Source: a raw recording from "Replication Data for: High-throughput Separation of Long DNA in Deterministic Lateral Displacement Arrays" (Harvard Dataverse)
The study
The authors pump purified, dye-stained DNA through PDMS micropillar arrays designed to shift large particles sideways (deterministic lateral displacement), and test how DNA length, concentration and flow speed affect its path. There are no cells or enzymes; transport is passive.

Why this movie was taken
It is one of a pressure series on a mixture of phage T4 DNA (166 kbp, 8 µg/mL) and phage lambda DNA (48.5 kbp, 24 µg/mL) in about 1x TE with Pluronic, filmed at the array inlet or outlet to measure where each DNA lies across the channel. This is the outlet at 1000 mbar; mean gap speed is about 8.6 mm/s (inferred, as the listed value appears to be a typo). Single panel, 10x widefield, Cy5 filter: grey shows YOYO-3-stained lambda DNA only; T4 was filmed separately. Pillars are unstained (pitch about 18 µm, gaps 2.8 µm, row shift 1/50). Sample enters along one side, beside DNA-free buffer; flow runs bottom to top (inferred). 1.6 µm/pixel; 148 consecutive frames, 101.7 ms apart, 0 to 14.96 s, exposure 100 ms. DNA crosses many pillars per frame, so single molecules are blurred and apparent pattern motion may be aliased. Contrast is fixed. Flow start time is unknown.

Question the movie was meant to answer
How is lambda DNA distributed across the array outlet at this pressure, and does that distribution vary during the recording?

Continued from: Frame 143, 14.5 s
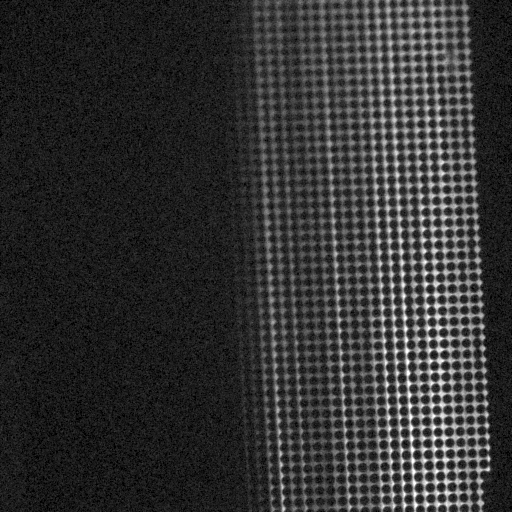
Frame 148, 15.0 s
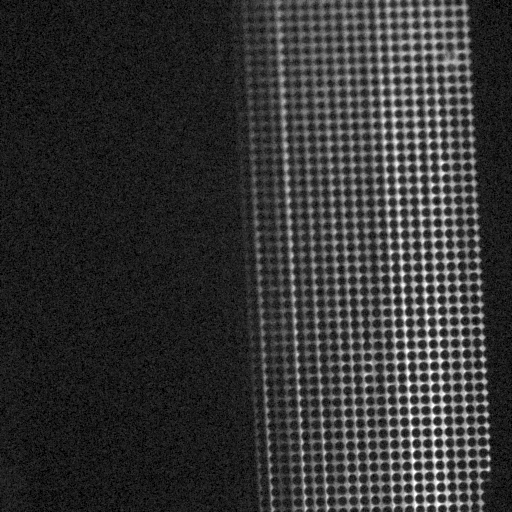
Lambda DNA is still being redistributed as the recording ends. The edge lane of 14.5 s fades over the next few exposures, but the mid-band lane strengthens from upstream at 14.7 s, is carried downstream by 14.9 s and only then weakens; by 14.8 s DNA refills much of the inner half. At 14.9 s a new lane, about two columns nearer the wall than the old edge lane, is strongest in the upstream part; by 15.0 s it spans the field, as expected for a sustained DNA-rich stream carried in by the flow. A weaker lane lies just outside the old edge lane's path, although the faint upstream limit has drawn in by about a column. No clear streak crosses the buffer.

Over these 15 s, lambda leaves the array as a broad, wallward-biased band whose internal distribution changes within tenths of a second, without lasting drift. Each upstream pattern reappears in the same columns about 30 rows downstream one exposure later, so the DNA moves at roughly 5 mm/s and keeps to its column, as bumping would predict. Columns vary almost independently, which fits DNA-rich stretches supplied column by column better than sideways sloshing of the band. Whether uneven loading or elastic flow makes them is unresolved. Because T4 is unseen, lambda's separation from it cannot be judged here.

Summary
Lambda DNA is carried passively through a PDMS pillar array, with YOYO-3 signal reporting its concentration. In this geometry, larger objects should be bumped along pillar columns, here away from the sample-side wall, while smaller ones zigzag with the fluid. Lambda is a soft coil, probably stretched in the gaps and mixed with unlabelled T4.

Lambda left the array as a band about 22 columns wide, peaking about five columns inside the wall and thinning toward a narrow buffer strip; a companion recording shows the array is about 30 columns wide. This bias lasted all 15 s without drift. Within the band, single-column lanes formed, faded and recurred within tenths of a second. The wallward share was high at 3.6, 9.8 and 12.6 s, the inner share at 3.8, 8.3 and 10.3 s, and the profile was briefly smoother at 13.0 s. Each pattern entered from upstream and reappeared in the same columns about 30 rows downstream one exposure later (correlation 0.93; about 0.1 for adjacent columns), giving roughly 5 mm/s. Wallward and inner signal varied independently (correlation 0.0), and neighbouring columns nearly so (0.1), which supports neither a rigid shift nor one sideways transfer. From 0.7 s, rare objects, probably clumps, crossed the buffer strip.

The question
The movie answers this largely. Lambda occupies a broad, wallward-biased band, and its distribution clearly varies. Frames at 0.0, 3.6, 8.0, 12.2 and 15.0 s all show the bias but different lanes, peak widths and inner edges. Total signal varies by only about 4% and the band's mean position by about a quarter of a column, whereas single columns vary by 10% near the wall and over 40% near the edge. A time-averaged position is therefore meaningful, but a single frame or edge would mislead.

The movie gives concentration, not flux, because velocity across the band is unmeasured, and it cannot show why the pattern varies. Single companion recordings of lambda suggest that pressure matters: its mean position lies about 10 columns from the wall at 200 mbar, 8 here and 7 at 3000 mbar. T4 at 200 mbar peaks about 21 columns out, beyond most lambda, but T4 at 1000 mbar was not examined. With an unknown flow start, slower change is untested.

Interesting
1. Lambda keeps to its column. Zigzagging fluid should have stepped one column toward the wall in about 60% of cases over 30 rows, yet lane patterns pass straight through, so much of this DNA is probably bumped. Fairly sure, unless the fluid itself drifts along the columns. Test: sparse labelled lambda over several hundred rows, beside a small-dye control.

2. Lanes come and go, but favour certain columns: two mid-band columns carry one in over 40% of frames, the column between them in about 10%. Similar single-column fluctuations occur at 200 mbar, with the pattern moving about five times slower, so they do not need this flow speed. Elastic waves were reported for lambda at 400 µg/mL [PMC10893274], against 32 µg/mL in total here, so uneven loading or clumps are at least as likely. Sure of the preference, unsure of the cause. Test: film inlet and outlet together, dilute the sample, and compare lambda alone with the mixture.

3. Twelve objects could be followed through two exposures (for example 1.3–1.4, 5.9–6.0, 8.5–8.7 s). None changed column over nearly 45 rows, and all lay one to five columns from the opposite wall. They look fully bumped, as lambda clumps or lambda–T4 complexes might be. Sure they are real objects following columns, unsure they are DNA. Test: two-colour imaging, with DNase treatment.

